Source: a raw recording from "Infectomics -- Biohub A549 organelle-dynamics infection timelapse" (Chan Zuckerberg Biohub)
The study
The archive collects live 3D timelapses of A549 human lung adenocarcinoma cells carrying a fluorescent organelle reporter and a viral-infection sensor, on a combined label-free and light-sheet microscope (Mantis). With this marker, uninfected cells and dengue-infected cells (MOI 5) were filmed, eight fields each.

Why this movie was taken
It is one uninfected control field (no virus or vehicle added), for comparison with infected wells. It was not chosen for what it shows and may be uneventful. Top panel: fluorescence, green = SEC61B (endoplasmic reticulum), magenta = mCherry viral-infection sensor. From general knowledge, not the record, such sensors are anchored in the endoplasmic reticulum and move into the nucleus once a viral protease cuts them. Bottom panel: label-free phase of the same field, one plane. 125 frames, 10 min apart, from 4 h to 24.67 h after the plate's other wells were infected (taking the archive's time as the first frame); 0.189 µm per pixel. Fluorescence is a projection that may not span the cells' whole depth, shown with fixed contrast and gamma 0.7; the brightest parts can saturate. Bleaching, drift and focus are uncorrected. Other fields of this well may overlap.

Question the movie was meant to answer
Without virus, how do the cells, their endoplasmic reticulum marker and the sensor's brightness and location behave over about 20 h?

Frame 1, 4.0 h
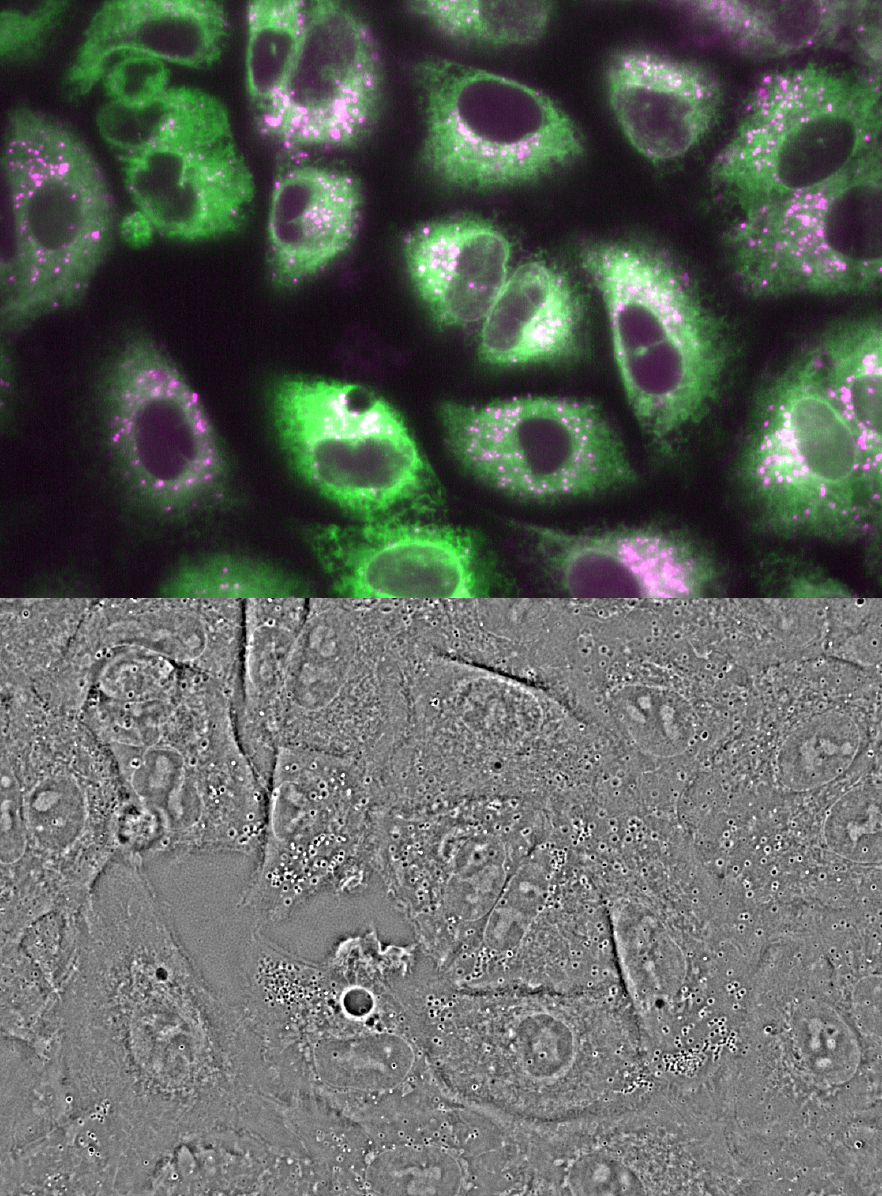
These A549 lung carcinoma cells form a nearly confluent sheet, their cytoplasm filled by endoplasmic reticulum, the membrane network where secretory and membrane proteins are made and where dengue would build its replication sites. SEC61B, a subunit of the protein-translocating channel, marks that network: dense around the nucleus, continuous with the nuclear envelope, and thinning into a fine mesh of tubules at the cell edge. If the mCherry sensor follows a published design, it stays tethered to the ER until viral protease frees it to enter the nucleus [PMC9640912]. With no virus here, the field tests how stable both signals are on their own.

At the start the cells look mostly healthy and in interphase, spread flat with clear nucleoli. Expression varies widely: the tight cluster at the upper left is rich in SEC61B but carries little sensor. The sensor does not simply trace the ER; it is concentrated in cytoplasmic puncta, often clustered beside the nucleus, probably lysosomes or autophagic bodies, where mCherry is known to outlast its fusion partner [PMC3931630], though aggregates are possible. Nuclei carry a faint sensor haze, about half the level of the surrounding cytoplasm. SEC61B over the same nuclei is only about a quarter of its surroundings, so out-of-focus light probably does not explain all the haze and a little freed mCherry may be inside; no nucleus looks activated. One nucleus is crossed by a SEC61B-positive strand, likely a nuclear-envelope infolding. A large round vacuole excludes ER in one bright cell, and small refractile granules, probably lipid droplets, crowd several others.

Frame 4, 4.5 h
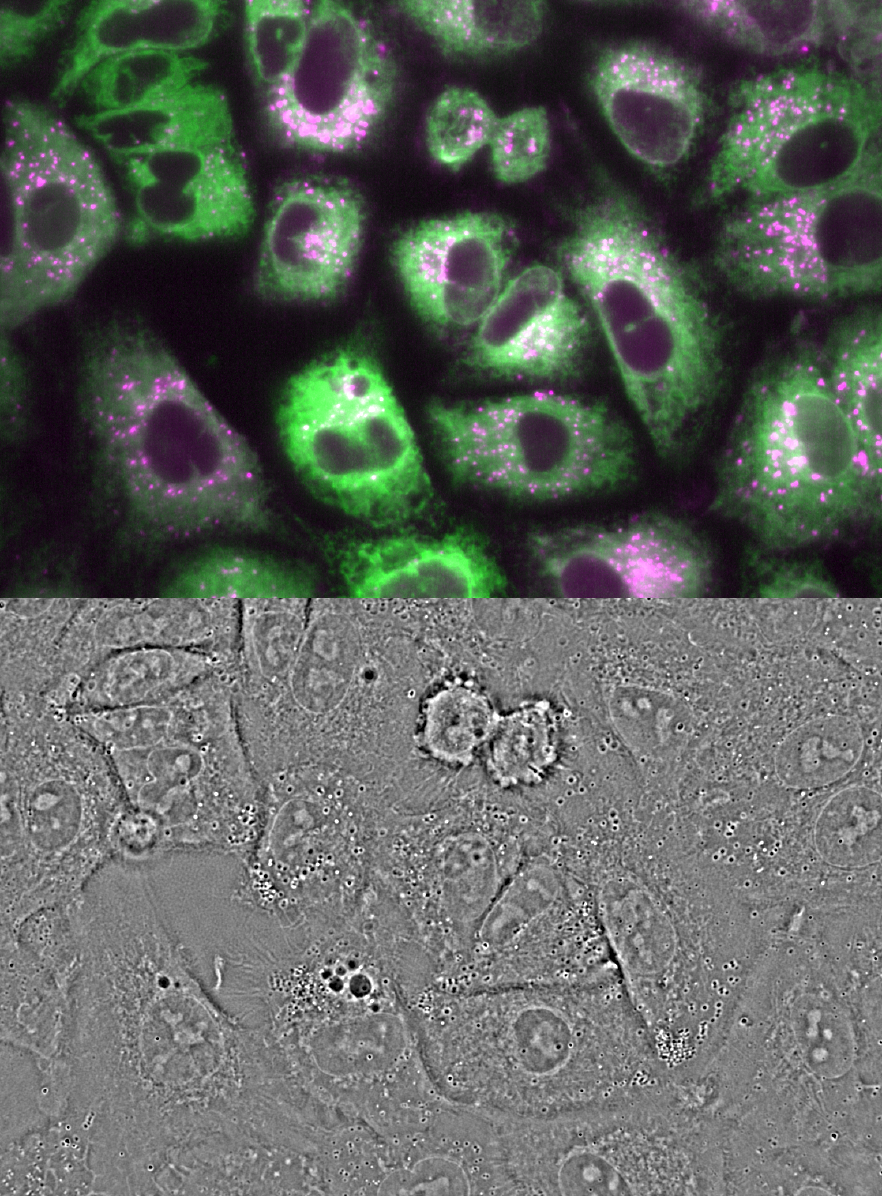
One cell in the upper middle of the sheet completed most of mitosis in 30 minutes, showing that this uninfected culture is cycling. At 4.0 h SEC61B still outlined its nucleus, but the mottled nuclear texture suggests that it was already in prophase, an exception to my interphase description. By 4.2 h the smooth nuclear outline had broken up and the cell's edges were pulling in. At 4.3 h it was round, with ER cleared from a central area probably occupied by spindle and chromosomes. It is now two rounded daughters joined at a narrow waist, so anaphase and furrow ingression fell within the last ten minutes. Both daughters inherited ER and sensor puncta, without organelle synthesis having to start anew.

The bright vacuolated cell now holds several ER-excluding vacuoles. Ruffles beside it at 4.0–4.3 h make macropinocytosis, fluid uptake by folding membrane, a plausible source. Interphase nuclei show no sensor accumulation.

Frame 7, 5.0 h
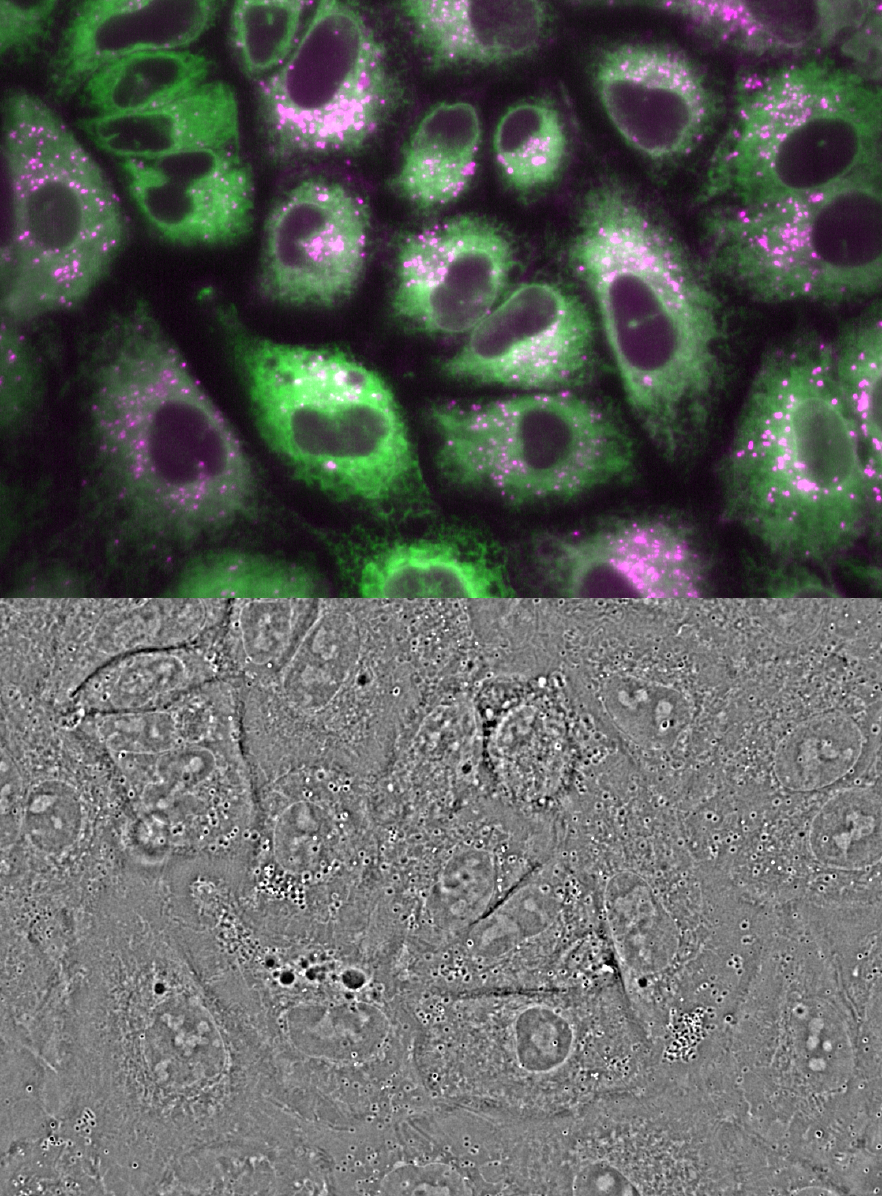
The daughters are leaving mitosis and rebuilding interphase architecture. At 4.7 h the blebbed surfaces had smoothed, the cells pressed together, and SEC61B surrounded narrow ER-free slots, probably compact chromatin. By 5.0 h these had widened into oval nuclei with ER rims, as expected when chromatin decondenses inside a re-forming envelope, though SEC61B alone cannot show that it has sealed. Sensor puncta stay outside, gathered beside each nucleus, so even envelope breakdown has not left visible sensor accumulation there. The sisters are out of step: one is flattening and re-adhering, while the other is still rounded.

The bright vacuolated cell is moving into the bare gap beside it. Branched ruffles appeared there at 4.7 h; by 4.8 h the cell had a tapered extension, and ER and granules now reach toward its tip. Actin-driven protrusion probably leads, with ER following along microtubules. Its vacuoles persist and have spread along the cell, so this cell remains motile despite them.

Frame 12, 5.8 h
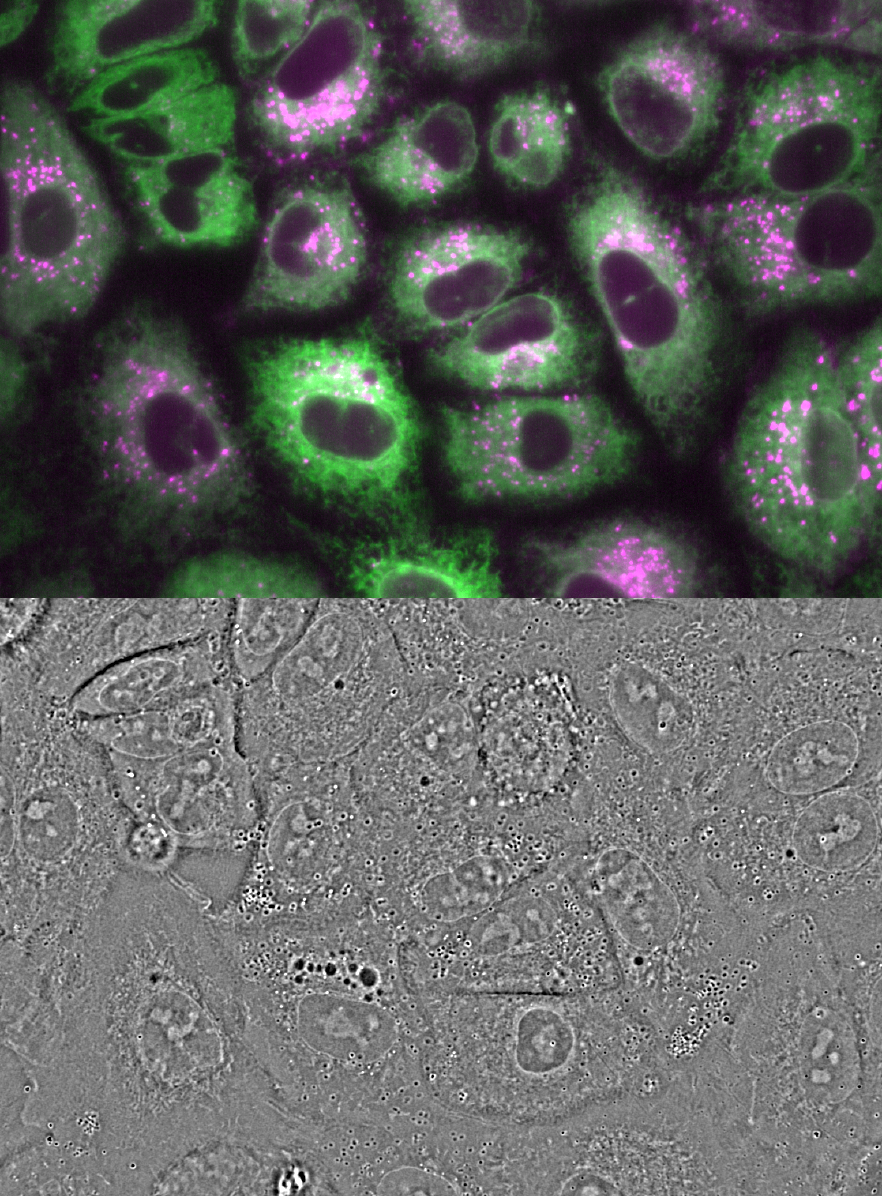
The bright vacuolated cell has pulled back its ER-filled extension. In SEC61B the taper is still present at 5.3 h and gone by 5.5 h; granules linger along the arm until about 5.5 h and then also withdraw, and by 5.8 h the cell is broader, with a lacy ER fringe around much of its edge. The arm probably failed to hold adhesion and was retracted by actomyosin. The gap itself is not reopening: phase shows bare substrate shrunk to well under half its 4.0 h area, so thin, ER-poor margins of the surrounding cells probably keep creeping in. The vacuoles persist, drawn up compactly beside the nucleus, so withdrawal did not depend on their loss.

The mitotic sisters remain out of step. One spreads around an enlarged nucleus with distinct nucleoli, consistent with resumed rRNA production, while the other is still rounded and blebbed over an hour after dividing. In the closely paired cells below them, one nucleus swung toward horizontal between 5.2 and 5.3 h, probably turned by cytoskeletal forces.

Sensor puncta remain cytoplasmic, and no nucleus gains signal.

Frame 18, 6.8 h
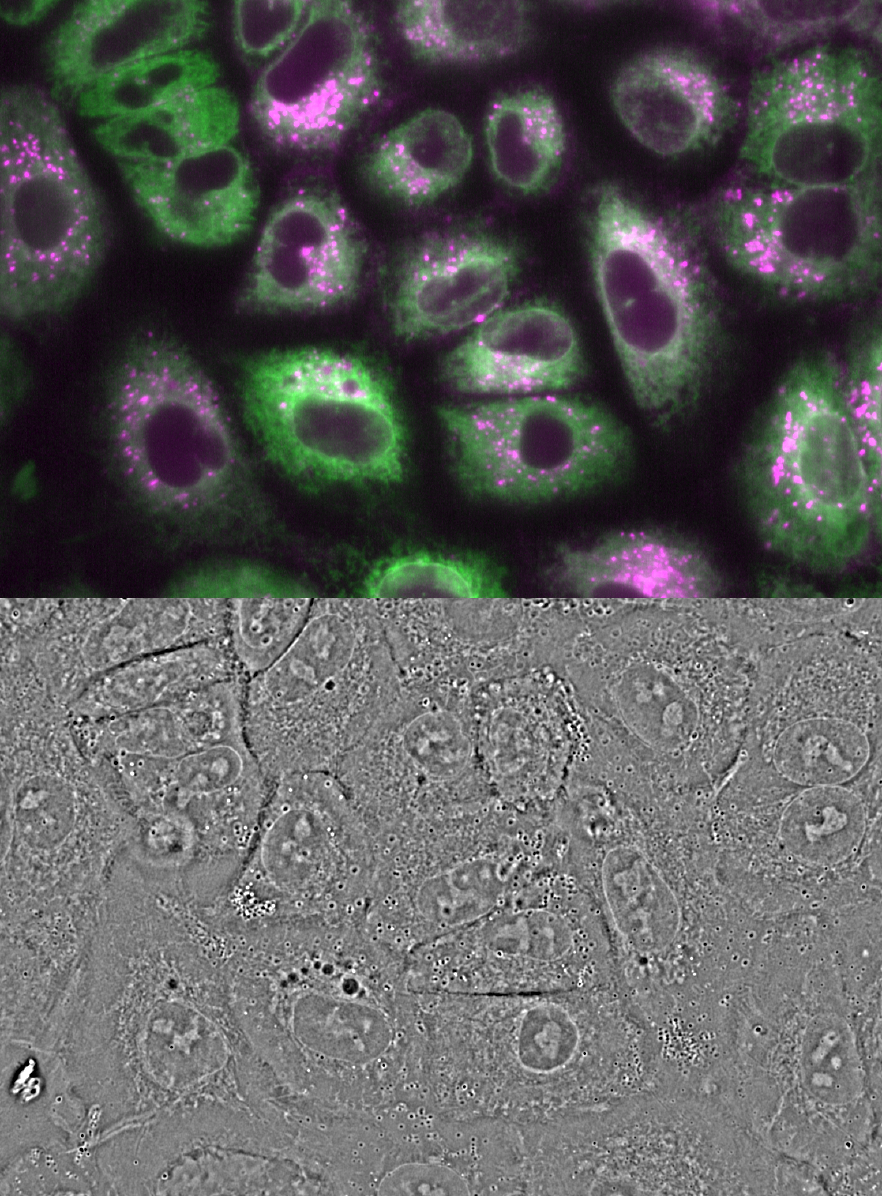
The late mitotic sister is finally returning to interphase shape. At 5.8 h it was still rounded and blebbed, with ER dividing its nuclear area into lobes; by about 6.3–6.7 h these had resolved into one oval nucleus with an indented SEC61B rim. The cell has since become more angular and pressed against its neighbours, though granules and folds still crowd its edge. Cortical relaxation and renewed adhesion probably drive this, at least an hour behind its sister.

Elsewhere the ER seems to withdraw from many cell edges, including the vacuolated cell's lacy fringe, while SEC61B haze and strands strengthen over several nuclei. This begins in one step at 6.3 h, when SEC61B brightness falls by about a sixth; other fields on the plate, an infected one included, drop at the same moment. A shift in the imaged depth or illumination therefore explains it, not coordinated ER collapse; the strands are probably envelope folds.

The vacuolated cell keeps its perinuclear vacuoles and reaches out again: by 6.8 h a narrow, granule-filled process points back into the remaining gap, with a faint corner of ER behind it, so the earlier withdrawal was temporary. Sensor puncta stay cytoplasmic, with no convincing sensor entry into nuclei.

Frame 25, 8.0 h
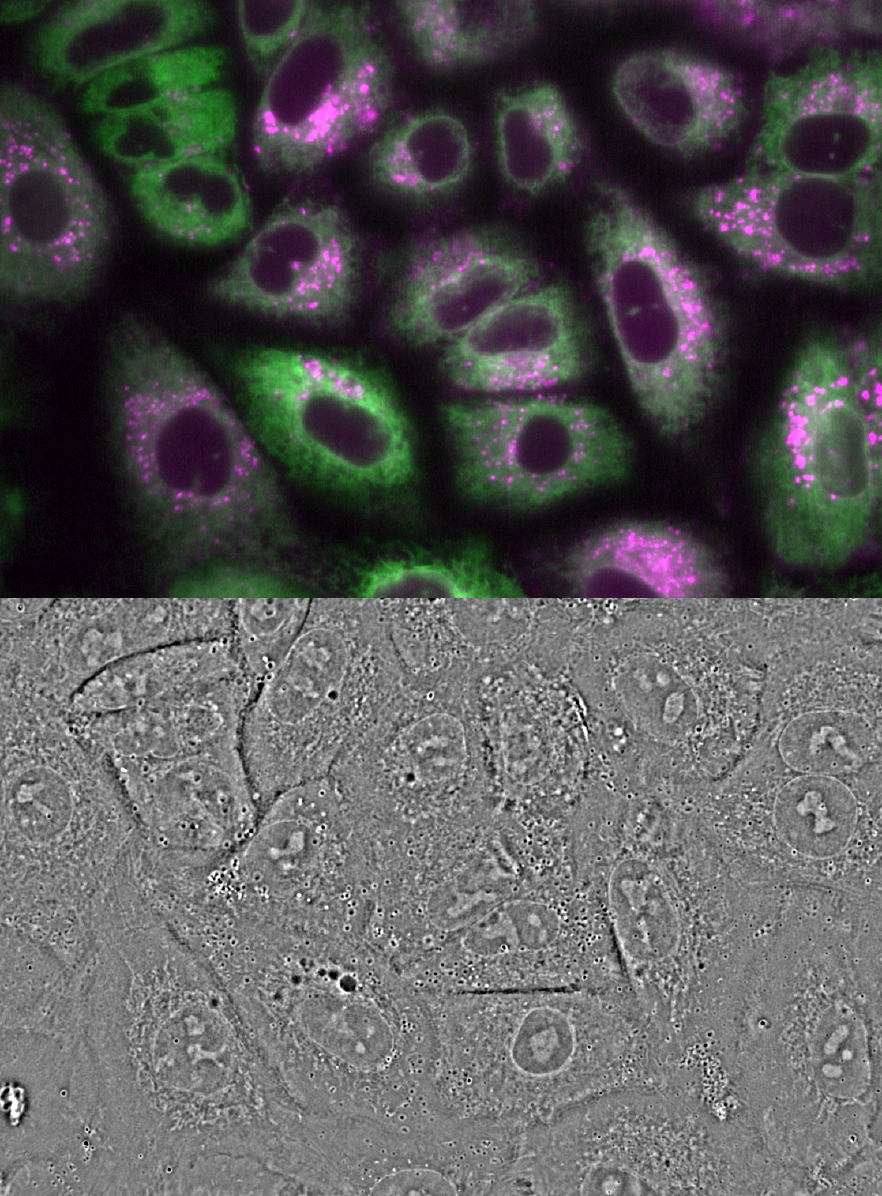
Between 6.8 and 8.0 h the sheet closes its bare gap while cells change shape against one another. The vacuolated cell stretches obliquely toward the gap, its ER tapering that way and its nucleus tilting with it, while the lowest cell of the upper-left cluster spreads down from the other side; bare substrate shrinks from roughly 450 µm² at 4.0 h to a few tens by 8.0 h. Protrusion into free space followed by contact between neighbours probably explains this. Its vacuoles fade from the SEC61B image but remain in phase, so they have not been lost. In the lower cell of the right-hand pair, the cytoplasm tapers away from the nucleus and carries sensor puncta into it, while the two closely paired central cells bring their nuclei side by side. The late mitotic sister keeps a granule-crowded edge more than three hours after division, so its re-spreading is incomplete.

By 7.7–8.0 h SEC61B haze has weakened over several nuclei and lacy ER reaches farther out in some cells. Background brightness drops in the same step, as it does in other fields, so this is weak evidence about the ER; one right-hand nucleus stays veiled, probably by overlying ER. A small SEC61B spot persists inside the elongated cell's nucleus, consistent with an envelope infolding. Sensor puncta remain cytoplasmic.

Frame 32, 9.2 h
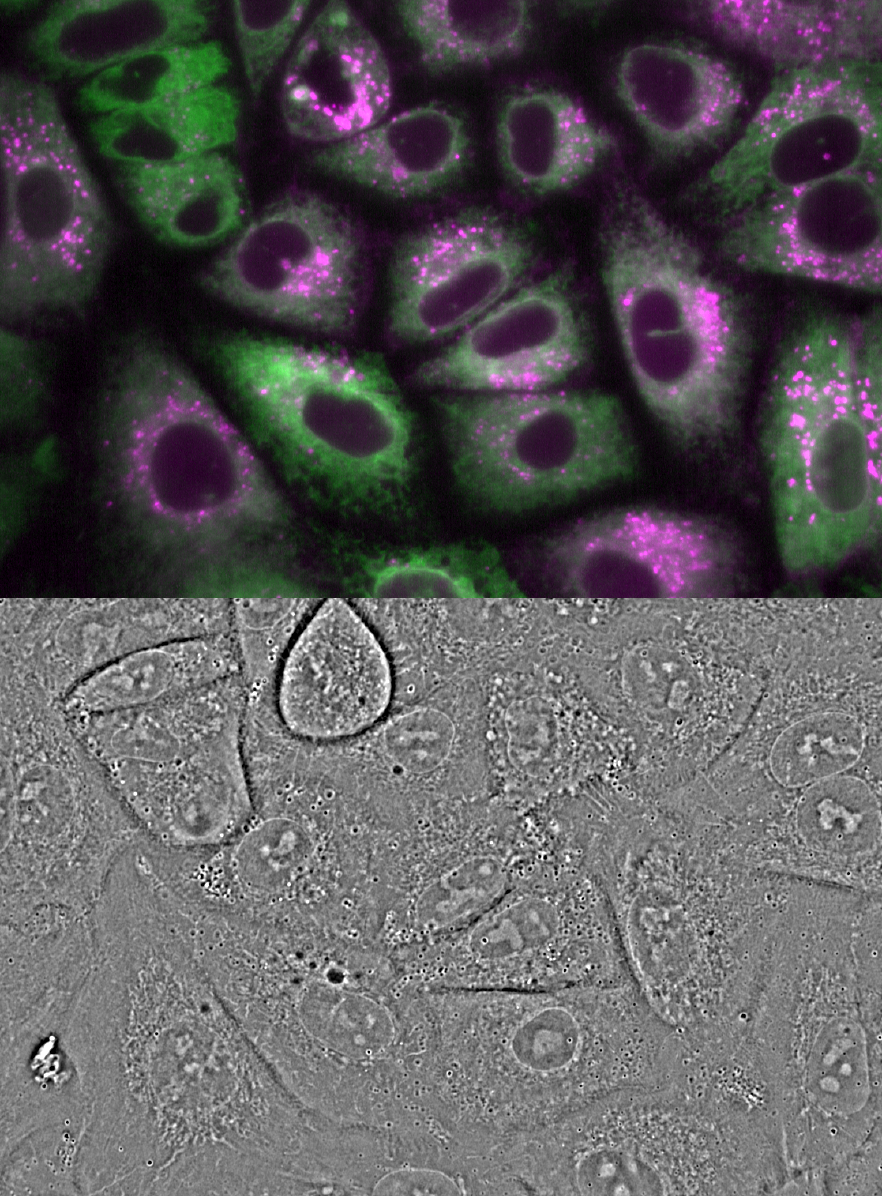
A second cell is probably entering mitosis: the sensor-rich cell near the top edge of the field. It stayed flat with a smooth nucleus until about 8.7 h, and by 8.8 h its edges were drawing inward. At 9.0 h SEC61B no longer traced a clean nuclear outline, and by 9.2 h the cell is teardrop-shaped, with a ragged ER-free centre and no visible nucleoli. Actomyosin rounding and envelope breakdown fit this best; no division is visible yet, so death is not strictly excluded. Its puncta encircle the centre. The cell below it extends ER toward the vacated space, probably spreading as its neighbour retracts.

In the elongated cell, the small SEC61B spot has become a strand running to the nuclear edge beside the clustered puncta, strengthening the infolding interpretation. One sensor spot lies over the upper right-hand nucleus, probably in an infolding or above it; no nucleus shows diffuse sensor gain. The late mitotic sister now pushes out a granular edge with thin fibres.

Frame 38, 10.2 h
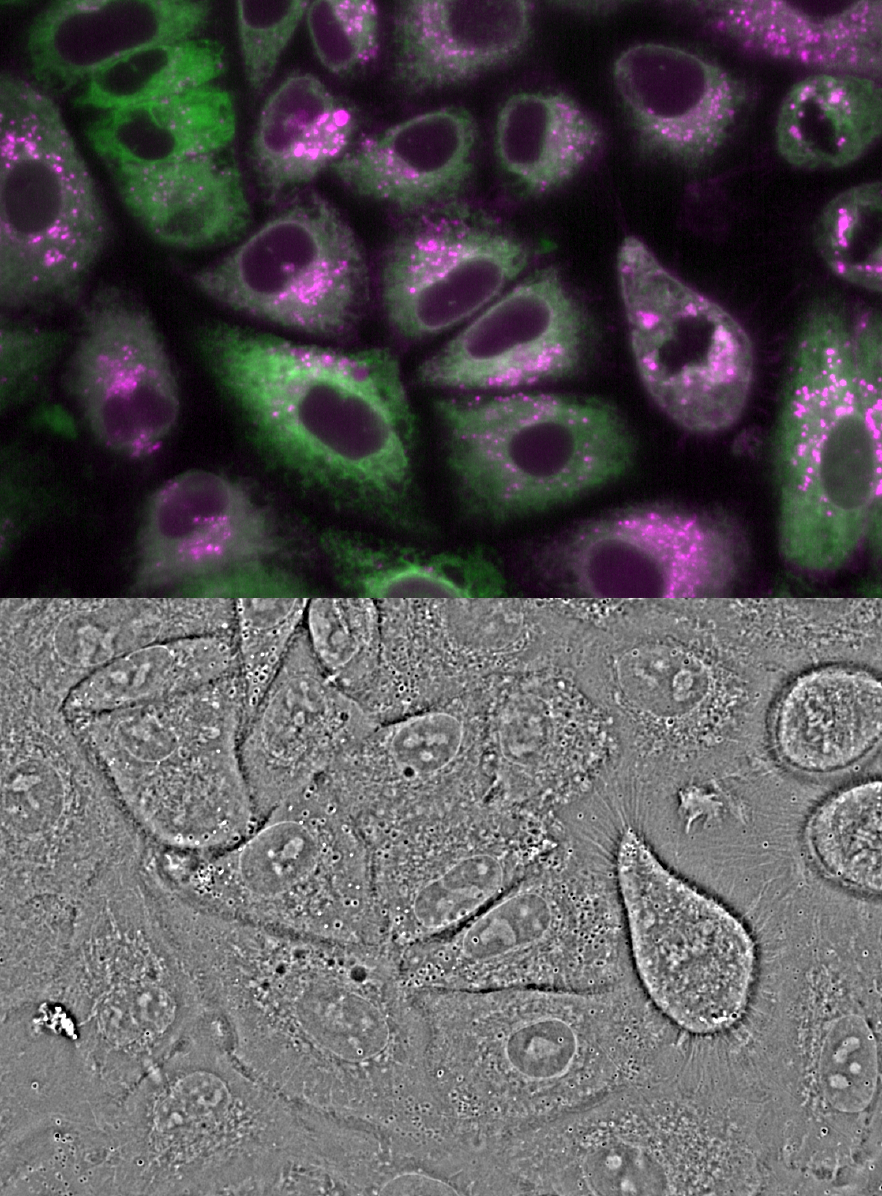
Mitosis now sweeps through several cells. The top cell had split into two round daughters by 9.3 h, which rules out death there; both have since flattened and regained nuclei. The large lower-left cell kept a smooth nuclear outline at 9.3 h, lost it as its edges retracted by 9.5 h, and had divided by 9.8 h. Its daughters re-spread within about 20 minutes, far faster than the earlier late sister.

The elongated cell and the neighbouring right-hand pair kept intact nuclei until 9.8 h, then lost their envelopes by 10.0 h. Their rounding leaves radiating retraction fibres, probably anchors that guide re-spreading. The pair's synchrony suggests they are sisters. In the elongated cell, the nuclear strand lengthened by 9.3 h and vanished with the envelope, supporting an infolding; ER then cleared from a central area, probably around spindle and chromosomes.

Sensor puncta stay clustered outside re-formed nuclei. The faint nuclear haze behaves differently: in the lower-left cell it falls by more than half in the ER-free centre, then returns in both daughters at about one and a half times its earlier level. A small soluble mCherry pool re-imported into the new nuclei could do this, as could overlying cytoplasm in compact daughters. One upper daughter carries enlarged puncta, perhaps clustered or fused lysosomes.

